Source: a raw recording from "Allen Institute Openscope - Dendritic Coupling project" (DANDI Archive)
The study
Awake head-fixed mice, free to run on a wheel, watch Gabor sequences or natural movies whose learned patterns are sometimes violated. The collection was made to ask whether coupling between apical dendrites and cell bodies of pyramidal neurons depends on how well visual input matches predictions.

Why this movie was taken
It is one excerpt of many and was not chosen for what it shows. Male mouse 690226 (Cux2-CreERT2;Camk2a-tTA;Ai93, 162 days), anteromedial visual area, GCaMP6f in layer 2/3 pyramidal neurons (brighter when calcium rises). Two planes recorded together by two-photon: left, nominally 39 µm, aimed at apical dendrites (may include upper somata); right, 164 µm, aimed at cell bodies. Bright cells can ghost at the same spot in the other panel. 160 frames, 0 to 50.11 s, each averaging 3 raw frames (9.5 Hz), about 0.31 s apart; denoised and motion-corrected by the authors; fixed contrast set separately per panel; scale not recorded. Clips: 'Touch of Evil' forward then reversed 0.8-9.8 s; 'flower' forward then reversed 10.8-19.8 s; 'Touch of Evil' reversed then forward 20.8-29.8 s, reversed 30.8-39.8 s, forward 40.8-49.8 s; blank screen between. Recorded running speed is 0 throughout.

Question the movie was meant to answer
Which structures in each plane change brightness, when relative to the clips and playback direction, and are changes in the two planes related?

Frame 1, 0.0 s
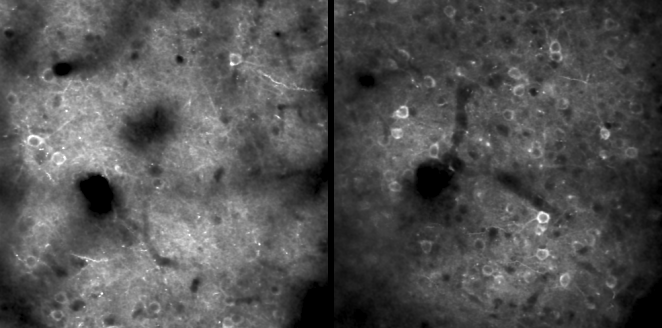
These are layer 2/3 pyramidal neurons of the anteromedial visual area, sampled at two depths. Each sends an apical dendrite toward the pia, where its tuft probably receives much of its feedback from higher areas, while basal and perisomatic inputs bring more feedforward drive. In other work, spikes can propagate back into the dendrites, and dendritic events can boost firing. The experiment asks whether this coupling shifts when familiar films run in an unexpected direction.

GCaMP6f fills the cytoplasm and is largely kept out of the nucleus, so somata in the deep plane appear as rings. The shallow plane is mostly a felt of fine processes too thin to separate, with a few dendrite segments, bright puncta and some ring-shaped upper somata, one with a process running from it. Blood vessels carry no indicator and stay dark; the large void at matching places in both planes is probably one vessel descending through the cortex.

The screen is blank, the mouse is still, and the first clip is 0.8 s away. A handful of somata and dendrites outshine dim neighbours, but a single frame cannot separate ongoing spontaneous activity from high indicator expression. This frame is therefore the reference for later changes.

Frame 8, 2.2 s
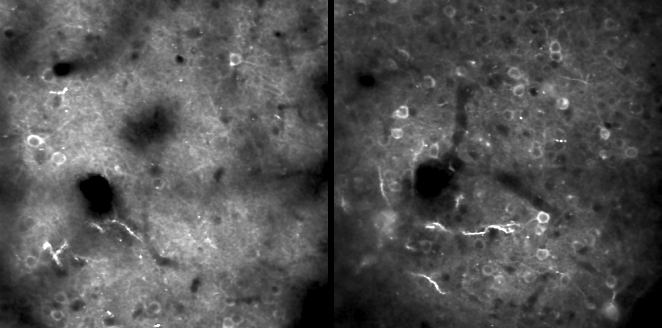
Single neurons fire one after another rather than the population responding together. Before the clip, an upper soma and its processes brighten in the shallow plane while deep somata flare, the brightest at 0.6 s; the deep ones are nearly dark by 1.3 s and the upper one is fading. A deep neuron at the lower-right edge, its long dendrites and a few separate shallow fragments then light together, near their peak by 0.9 s. Its first faint rise falls in the frame that spans film onset at 0.8 s, so a trigger by the film is neither shown nor excluded.

About 1.1 s into 'Touch of Evil', several deep dendrites brighten together around a blurred, out-of-focus soma beside the large vessel. They are probably arbors of one neuron whose spikes spread calcium through its branches. Shallow branches rise over the same frames, and most lack a deep counterpart at the same spot, so they are not simply ghosts; they may be that neuron's tuft, but the link is untraced. One presentation cannot separate a visual response from spontaneous firing.

The process of the first frame's upper-right cell has largely faded by 0.3 s, and a thin shallow dendrite below the large vessel fades by 0.6 s, so both were decaying calcium transients that began before the recording.

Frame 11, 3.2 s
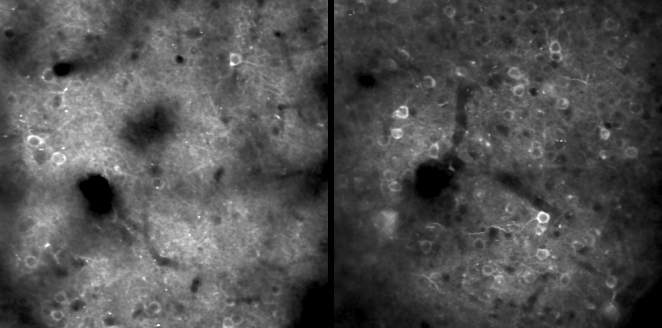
The dendritic event beside the large vessel ends here. The scattered deep branches stay bright through 2.5 s, drop sharply together by 2.8 s and are only faint threads by 3.2 s. Shallow branches fade over the same frames, with some remnants at 2.8 s. This shared rise and fall strengthens the idea of one neuron's arbor, or several tightly synchronised cells, but does not trace the connection between planes.

The blurred soma stays well lit as its presumed dendrites dim. Thin processes have more membrane per unit volume, so they probably clear calcium faster than a cell body, though out-of-focus light and denoising make the comparison loose. The brief hold before the drop may reflect continued spiking, or display saturation hiding an earlier decline.

The film is still running, so the event is not sustained by the clip as a whole. An upper-right deep soma also dims, while the bright ring-shaped cell by the oblique vessel stays bright, so activity remains cell-specific.

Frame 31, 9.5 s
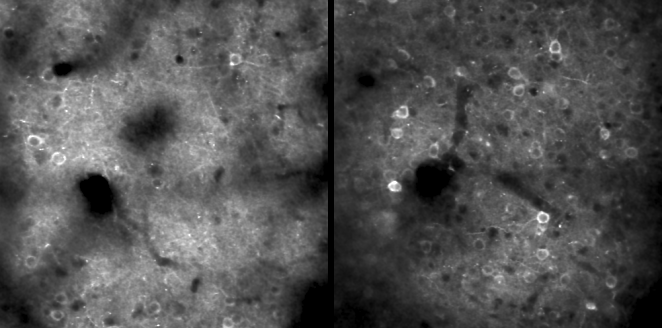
The cells keep taking turns, and the neuron beside the large vessel probably fires again. Its blurred soma fades by 5.4 s; the same scattered deep dendrites and nearby shallow branches then begin brightening at 7.9 s and peak with the soma at 8.2 s, at about half the first event's strength in both planes. The dendrites have largely cleared by 8.5 s while the soma lags. This second shared transient strengthens the single-arbor reading, although the tuft link remains untraced. If the film reverses at its midpoint, near 5.3 s, the two peaks straddle that point almost symmetrically, so the cell may respond to the same scene played both ways. Chance repetition is equally possible until the clip returns.

No population-wide change appears around 5.4 s. Single deep somata fire in turn: two close together at 3.8 s, one very bright near the lower-right edge at 5.7 s, one upper cell at 8.8 s and one left of the large vessel at 9.1 s, before the clip ends. At 6.3 s an upper soma and several shallow puncta and short branches light up with little deep counterpart, perhaps tufts of cells outside the deep plane. The ring cell by the oblique vessel stays bright throughout, suggesting high expression or sustained firing.

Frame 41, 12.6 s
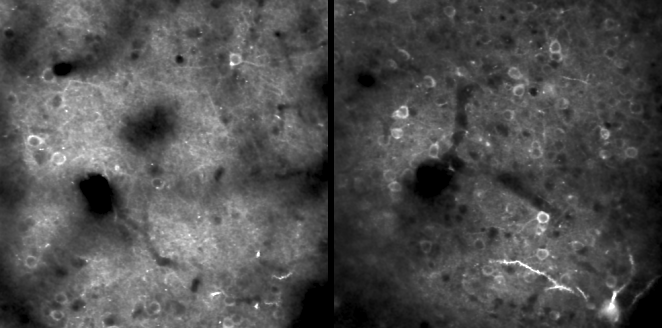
Several deep neurons now fire nearly together, so the earlier picture of cells taking turns is incomplete. One of two touching somata is already bright at 9.8 s, as the first clip ends, together with shallow branches below the upper-left vessel. At 10.1 s, on the blank screen, both touching somata, a blurred neighbour and a more distant cell flare, while the upper-right shallow neuron and its processes brighten. Most are near baseline by 11.0 s. This could be a response to the film ending or a spontaneous burst that began around it; other offsets can test that.

During 'flower', a shallow dendrite near the upper-left vessel brightens from 11.0 s, stays lit through 12.0 s and fades by 12.6 s, with no matching deep branch. Its soma may lie outside the deep plane, or the event may be local to the dendrite.

By 12.6 s, about 1.8 s into the film, the lower-right neuron that fired at 0.9 s lights again through its soma and long branches, absent at 12.0 s. The same shallow fragments light too, without copying the deep branch shapes, and are already rising at 12.3 s. They are probably its tuft, making this the strongest candidate so far for coupled activity, though saturation and coarse sampling leave the order of soma and tuft unresolved.

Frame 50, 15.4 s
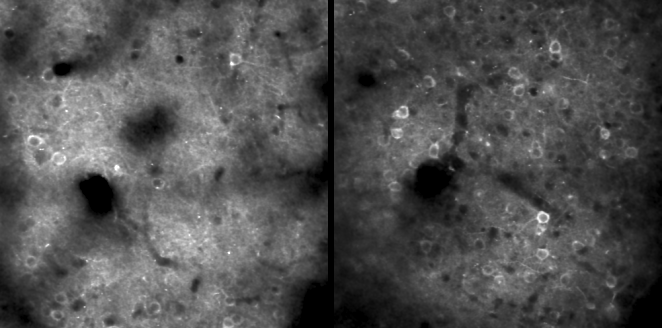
The lower-right neuron stops firing and clears its calcium branch by branch. By 13.2 s its long deep dendrites have collapsed to faint threads and the shallow fragments above have vanished, while the soma stays bright and dims gradually until about 15.4 s. The shared loss in both planes strengthens the reading that those fragments are its tuft, although no connecting trunk is traced and their order of onset remains unresolved. The slow soma repeats the pattern beside the large vessel, as expected if thin dendrites clear calcium faster than a larger cell body, but clipped brightness prevents a fair rate comparison.

Firing then passes to other cells. A deep soma below and right of the ring cell is bright at 13.2 s and fading by 13.6 s. At 13.9 s a deep soma bordering the large vessel flares, as does an upper soma with a short process in the shallow plane; neither has a matching ghost. The shallow cell is dark again by 14.5 s, suggesting a brief burst.

The ring cell stays bright. The film's midpoint, near 15.3 s, is too recent to judge any reversal response.

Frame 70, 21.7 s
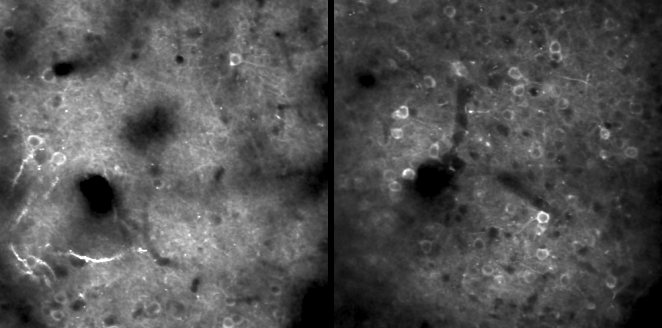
A sparse set of apical dendrites fires strongly early in reversed 'Touch of Evil'. Before that, the second half of 'flower' brings no population-wide change, so its reversal near 15.3 s evokes no obvious common response; single cells still take turns. Two upper-right deep somata burst strongly at 16.7–17.0 s, and another deep soma is bright at 19.2–19.5 s, before the film ends, and has faded by 20.8 s.

Long shallow branches around the large vessel and toward the field edge are barely visible at 20.8 s, rising at 21.1 s, about 0.3 s into the clip, and blazing at 21.4–21.7 s. Calcium filling several long segments suggests a dendritic spike or back-propagating action potentials, rather than isolated synaptic inputs. A deep soma bordering the vessel and a blurred soma higher up brighten from 21.4 s, one frame after the dendrites begin, without copying the branch shapes. Either could be the parent if calcium simply shows sooner in thin branches, but no trunk is traced, and the order gives no support to a soma leading.

The lower arc of this set was already fading in the first frame, before any listed clip, so these dendrites can also fire without this opening.

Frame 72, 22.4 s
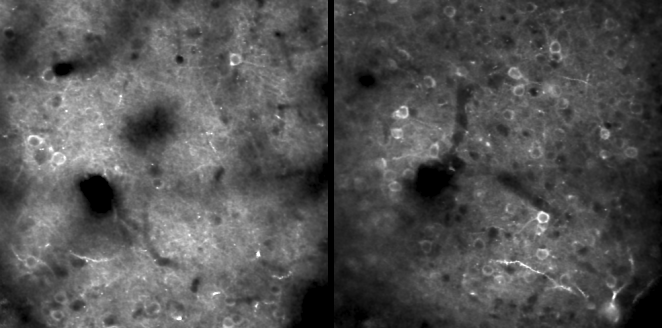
The lower-right neuron fires again, with calcium rising in both planes within one frame step. Its soma, long deep branches and the shallow fragments above it are not lit at 22.1 s and are bright together at 22.4 s. This repeats the 0.9 s and 12.6 s pairings, and the shallow pattern again does not copy the deep branches, strengthening the tuft interpretation. A spike propagating back into the dendrites would explain the joint onset, but 0.31 s sampling cannot show whether soma or tuft led. The first event rose as forward 'Touch of Evil' opened, the second came 1.8 s into 'flower' and this one 1.6 s into reversed 'Touch of Evil', so firing is tied neither to one film nor to one delay from onset.

The dendrites around the large vessel, meanwhile, decay steadily, leaving faint threads. Both candidate parent somata have already dimmed by 22.1 s, while the longest branch is still bright. That somewhat weakens both matches, since earlier cells lost dendritic signal before somatic signal.

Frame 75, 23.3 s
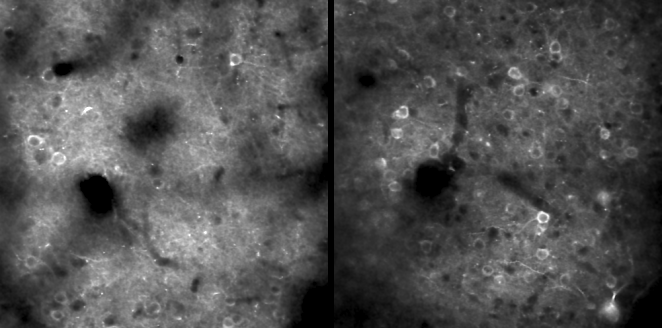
The lower-right neuron's latest event ends in both planes together. Its deep branches and the shallow fragments above stay lit through 22.7 s; by 23.0 s the branches are thin threads and the fragments have faded to under half. With the joint onset, this makes a third complete cycle shared across planes, after 0.9 and 12.6 s, so the tuft interpretation gains weight, though no trunk is traced. The soma is brighter at 22.7 s than at 22.4 s and still well lit at 23.3 s, consistent with calcium building up and clearing more slowly in a cell body than in thin dendrites; further spikes could also explain its later peak.

Other cells fire independently. An upper deep soma and one left of the large vessel flare at 22.7 s, then dim, without matching shallow ghosts. A short shallow branch between the upper-left and central vessels, which also lit at 6.6 s, brightens by 23.0 s, and a blurred deep soma right of the ring cell rises through 23.3 s. They are far apart laterally, so nothing here links them.

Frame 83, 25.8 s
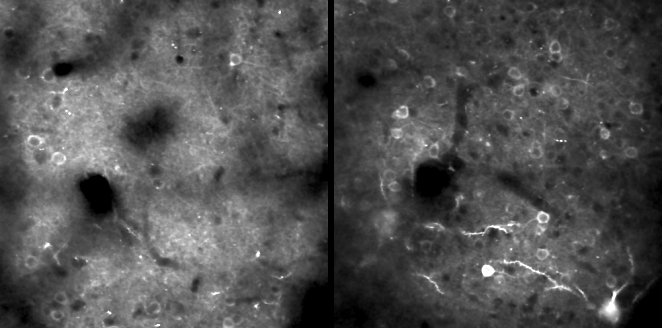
Three or more deep neurons fire within about 0.6 s around the time 'Touch of Evil' should switch from reversed to forward, near 25.3 s. A deep soma left of the lower-right neuron's branches is already flaring at 25.2 s, in the frame that spans the switch, and was edging up before it, so the switch may not have triggered it. By 25.5 s its ring has filled, while the lower-right neuron's long branch and shallow fragments above it begin to brighten. By 25.8 s that neuron's soma and branches blaze with the fragments. This fourth paired event again supports tuft and soma sharing calcium, without showing which leads.

The blurred soma beside the large vessel and scattered deep branches also light at 25.8 s, so this neuron has probably fired too, but its shallow branches reach only about a quarter of their 2.2 s level while the deep ones reach about two thirds. A mirrored scene response would predict an event near 24.0 s, but its branches stay dim at 23.6 and 24.3 s, which weakens that idea. A shared response to the reversal is possible, yet the earlier midpoints evoked nothing similar, and chance synchrony remains.

Before this, an upper-right deep soma flares alone at 23.6 s and fades by 24.9 s.

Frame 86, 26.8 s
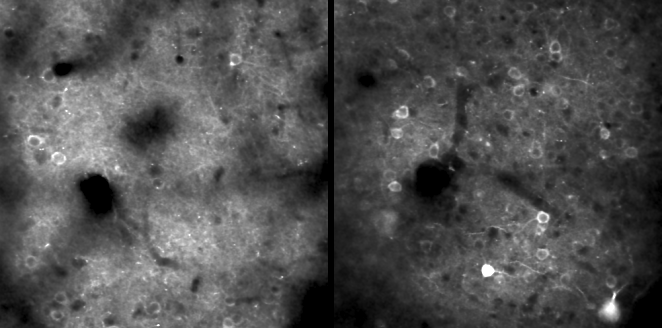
The two neurons with long dendrites have probably stopped their bursts, and their branches are clearing calcium while the somata lag. The deep branches near the large vessel dim by 26.2 s and are threads by 26.5 s. The lower-right neuron's long branch holds level from 26.2 to 26.5 s, its soma still climbing, and becomes faint by 26.8 s, so it probably fired again about 26.5 s before stopping. Shallow fragments above the lower-right neuron follow the same course and the branches near the vessel fade with theirs, further shared declines that support the tuft reading.

The soma that flared at 25.2–25.5 s remains saturated with its short process lit, suggesting a strong or continuing burst. A faint shallow patch at its matching position copies its outline, as expected of a ghost, so very bright deep cells do leak a little signal upward. That leak is diffuse and weak; it cannot account for the sharp, brighter fragments above the lower-right neuron.

A deep soma just left of the large vessel begins to rise at 26.8 s, after the shared event.

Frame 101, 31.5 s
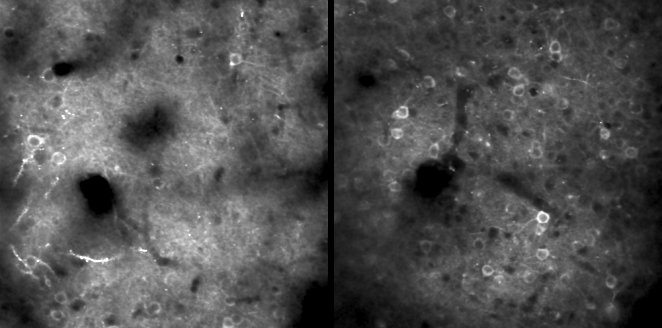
The apical dendrites around the large vessel and toward the field edge fire again as reversed 'Touch of Evil' restarts. Their long shallow branches are dark at 30.9 s, barely raised at 31.2 s and blazing at 31.5 s, about 0.7 s into the clip. The similar event near 21 s began about 0.3 s after reversed playback started, so a response to this opening is more plausible, though two presentations with different delays cannot exclude chance. The forward clip at 40.8 s can test whether direction matters.

No deep soma brightens with them: both cells proposed as parents at 21.7 s stay dim, which makes either an unlikely parent. An upper soma above the outermost branch fills at 30.9–31.2 s, just before them. It did not do so around 21 s, so it need not be the parent, which may lie outside both fields.

Other cells take turns. The soma left of the vessel peaks at 27.1–27.4 s and is nearly dark by 28.4 s. The ring cell by the oblique vessel, bright throughout, shows a brief extra flash at 28.4–28.7 s, so its steady glow is at least partly baseline on which transients ride. The soma that flared at 25.2 s fades by 28.4 s, then climbs strongly to 30.3–30.6 s, into the blank, before dimming. The lower-right soma clears calcium over several seconds.

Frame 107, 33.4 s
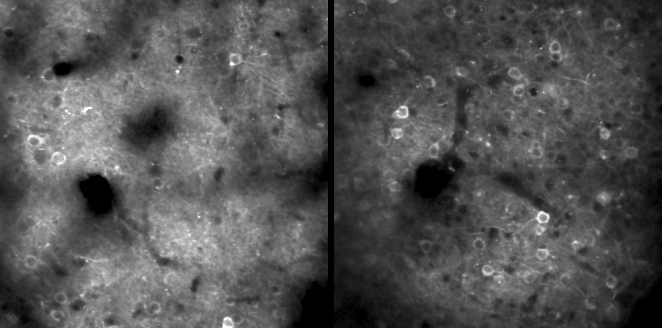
The apical dendrites around the large vessel and toward the field edge finish one shared event. All their segments peak at about 31.8 s, drop together by 32.1 s and are mostly gone by 32.8 s, with only the arc below the vessel lingering as a thin thread. This synchrony favours one neuron, or a few firing together. The parent need not be deep. Several segments slope back toward a point just beyond the field edge, and in another recording from this mouse an upper soma at about that place fires together with a fan of branches, so the parent is probably an upper cell just out of view. The bright upper soma that the outermost branch passes under barely changes here and is a weaker candidate.

As the dendrites fade, two deep somata burst. The one above and left of the vessel fills abruptly at 32.1 s, and a short shallow branch beside its position brightens in the same frame. The pairing is probably coincidental: the same branch lit at 6.6 and 23.3 s while this soma was dark, and here it stays lit to 33.4 s as the soma dims. The other soma, which flared at 25.2 s, peaks at 32.5 s with its process lit and only a faint ghost. Both start too late to have triggered the dendritic event.

An upper soma at the lower edge is bright by 33.1 s.

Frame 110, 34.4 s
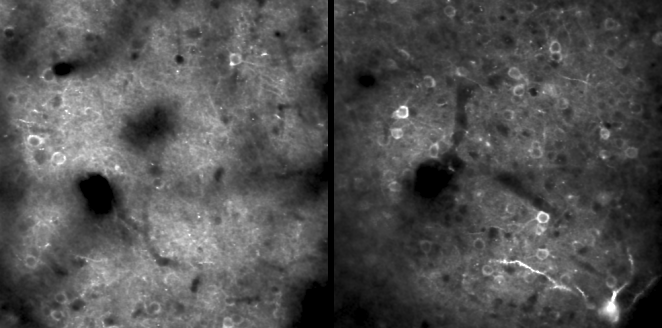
The lower-right neuron fires a fifth time. Its soma and deep branches are dark at 33.7 s, clearly lit by 34.0 s and saturated by 34.4 s. The distant branches brighten in the same frame as the soma, as expected if action potentials invade the dendrites, and the growth over two frames suggests repeated spikes.

The shallow fragments that lit with all four earlier bursts stay dark this time, although the deep branches are as bright as before. A shallow segment above the long branch brightens slightly at 34.4 s, but it was not among those fragments and need not belong to this cell. The shallow plane is neither displaced nor blurred, so a focus shift is an unlikely cause. Either the spikes failed to carry calcium into the presumed tuft, or the fragments belong to a separate cell that usually fires with this one.

This event starts about 3.2 s into reversed 'Touch of Evil', whereas the one at 22.4 s came 1.6 s after that film's earlier reversed start, so locking to the same opening scene looks less likely.

Elsewhere, the bright upper soma at the lower edge has faded by 33.7 s, while two far-apart upper deep somata flash briefly then. Thin shallow branches near the left-edge upper soma light by 34.4 s.

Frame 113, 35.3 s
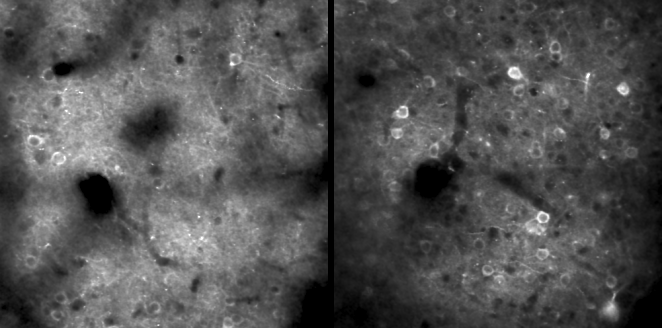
The lower-right neuron ends its fifth burst: its long branch drops sharply by 34.7 s and is a thread by 35.0 s, while the soma dims more slowly. The shallow fragments that usually accompany it never light, so this burst passed without visible calcium in its presumed tuft. The different shallow segment above the long branch is brightest at 34.7 s, a frame after the deep peak, and has largely vanished by 35.3 s; since it stayed dark in the earlier bursts, it more likely belongs to another cell than to a late wave travelling from soma to tuft. In layer 5 neurons of primary visual cortex, a large share of somatic events also fades before reaching the distal tuft [PMC6974354], so failed spread is a reasonable guess here.

By 35.3 s a new group fires: two upper deep somata, an upright process between them and a blurred cell beneath the ring cell. The upper-right shallow neuron's long process already brightens at 35.0 s, so the deep somata do not visibly lead it, and nothing traces it to either. No direction change is listed here, so near-synchronous firing like that at 25.5 s need not require a playback reversal. Thin branches near the left-edge upper soma have faded.

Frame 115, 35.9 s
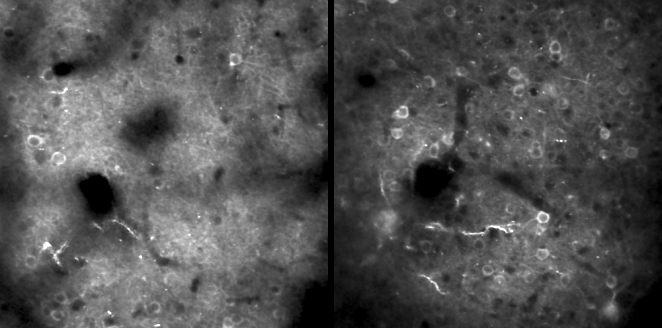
The neuron beside the large vessel probably fires again, with calcium rising in both planes over the same two frame steps. Its scattered deep branches, at most faint threads at 35.3 s, strengthen by 35.6 s and blaze at 35.9 s. The blurred soma is barely raised at 35.6 s and clearly lit only at 35.9 s. This need not mean the dendrites fired first, because thin in-focus branches show calcium sooner than a larger, out-of-focus cell body. Shallow branches below and left of the vessel begin at 35.6 s, then more light near it and by the upper-left vessel, without copying the deep shapes. The repeated pairing supports a tuft, though no trunk is traced.

The previous event, near 25.8 s, also came about half a second past a clip's midpoint. No direction change is listed here, so reversal is not required; a shared timing or chance remains possible.

The earlier group was brief: its two upper deep somata, upright process and blurred cell fade by 35.9 s, as does the upper-right shallow process.

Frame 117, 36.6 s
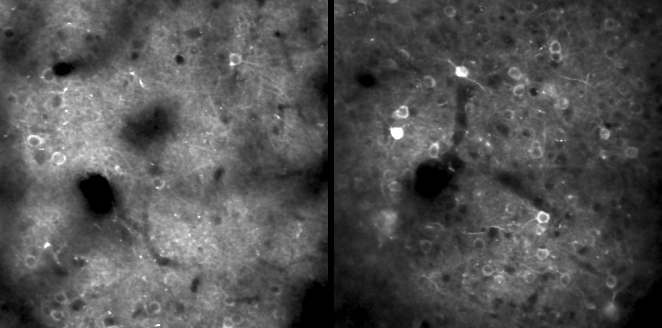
The neuron beside the large vessel ends its burst. Its deep branches weaken at 36.2 s and are threads by 36.6 s; the presumed tuft segments below and left of the vessel and by the upper-left vessel dim over the same frames. The blurred soma changes less, as before. Another joint rise and fall supports a shared arbor, still without a traced trunk.

Two other deep neurons then fire. One above and left of the large vessel goes from a dim ring to saturated within one step at 36.2 s, with no shallow branch beside it. A second, at the upper end of the narrow upright vessel, is partly raised at 36.2 s, then bright by 36.6 s with two processes lit, probably from repeated spikes. Two short shallow segments close to that soma's position follow the same course, already at half strength at 36.2 s and peaking at 36.6 s. They form broken pieces rather than the soma's outline or the smooth deep process, and start when that process is still dim, so they are probably dendrite of this cell rather than a ghost, though no connection is traced.

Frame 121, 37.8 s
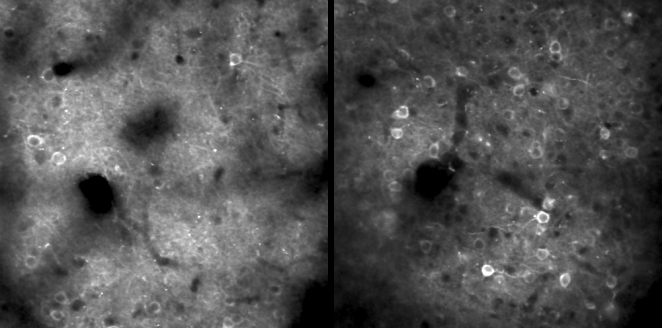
Several deep neurons fire within the same frame step after the two earlier bursters clear their calcium. The soma above and left of the large vessel drops sharply by 36.9 s, its dark nucleus reappearing as cytoplasmic signal falls. The one at the top of the narrow vessel dims over about three frames, and the short shallow segments near it fade alongside, to about half by 36.9 s and a quarter by 37.2 s. This matching rise and fall favours a dendrite of the same cell, without the clear dendrite-before-soma order seen in larger bursts.

Only small flickers appear until 37.8 s. Then a lower deep soma, the one that flared at 25.2 s, fills with its process lit, while another soma to its right, a blurred cell touching the ring cell and a distant upper-right cell all brighten. The two lower cells also fired within a frame of each other at 0.3–0.6 s, which hints at shared input. None of the group has a shallow branch matched to it, so somatic firing need not produce visible signal at that depth; their tufts may lie elsewhere. The reversed clip is still running, so neither its onset nor its end explains this cluster; shared input or chance could.

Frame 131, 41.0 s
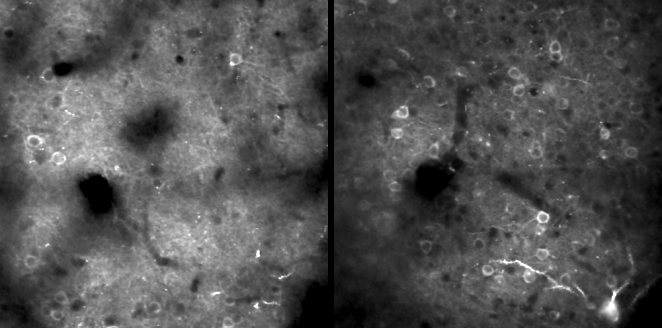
The lower-right neuron fires a sixth time, now with its presumed tuft strongly engaged. Its soma and long deep branches are dark at 40.3 s and blaze at 41.0 s, together with the usual shallow fragments, which do not copy the branch shapes. After their silence at 34.4 s, this shows that calcium in this presumed tuft varies between bursts of similar deep brightness, as it would if spike number, local inhibition or local dendritic input differed. Fragments and branches already rise at 40.7 s, in the frame that spans the forward clip's start at 40.8 s. The first burst rose across the same forward opening at 0.8 s, and none followed so closely on the other clip starts. A response to this opening is therefore possible, but the rise may precede it and two trials prove little.

Earlier, the 37.8 s cluster splits. Most of its cells are dim by 38.4 s, but the lower deep soma stays saturated from 38.1 s with its process lit, clearly fading only by 39.4 s. A shallow patch with the soma's outline appears at its matching position, stronger than in its earlier bursts and probably a ghost of a larger event that clipping hides in the deep plane.

In the blank, thin branches beside the left-edge upper soma light at 40.0 s and fade by 41.0 s, without deep counterpart.

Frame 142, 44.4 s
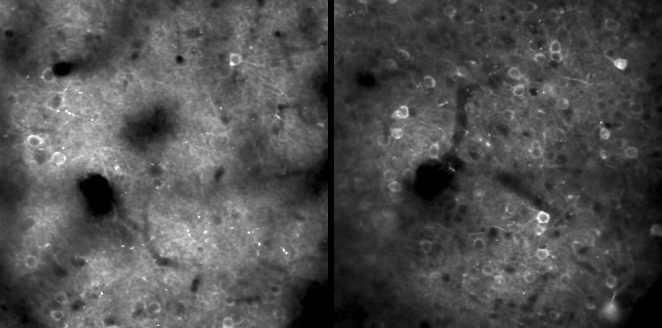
The lower-right neuron ends its sixth burst and then fires again. By 41.6 s its deep branches are threads and the shallow fragments have fallen to about a third, vanishing soon after, while the soma lags. At 42.5–42.9 s the soma brightens strongly once more, whereas the long branches reach only about a fifth of their earlier level and the shallow fragments about a third. The fragments thus light with little deep dendritic signal here and stayed dark with much of it at 34.4 s, so tuft calcium does not simply scale with the burst seen below.

The forward clip provides the awaited test. The dendrites around the large vessel, which began to fire 0.3–0.7 s into both reversed starts, stay dim through 43 s, as they did after the first forward start. That fits a direction preference, but so few trials cannot exclude chance, and their fading arc at 0 s shows they can fire at other times. The blurred neuron beside that vessel also stays quiet at 42.2 s, so its response to the first forward showing did not repeat, which weakens scene locking.

An upper deep soma flashes at 43.2 s. By 44.4 s an upper-right soma, another at the right edge and, separately, the left-edge shallow branches and scattered lower puncta light, without clear matches between planes.

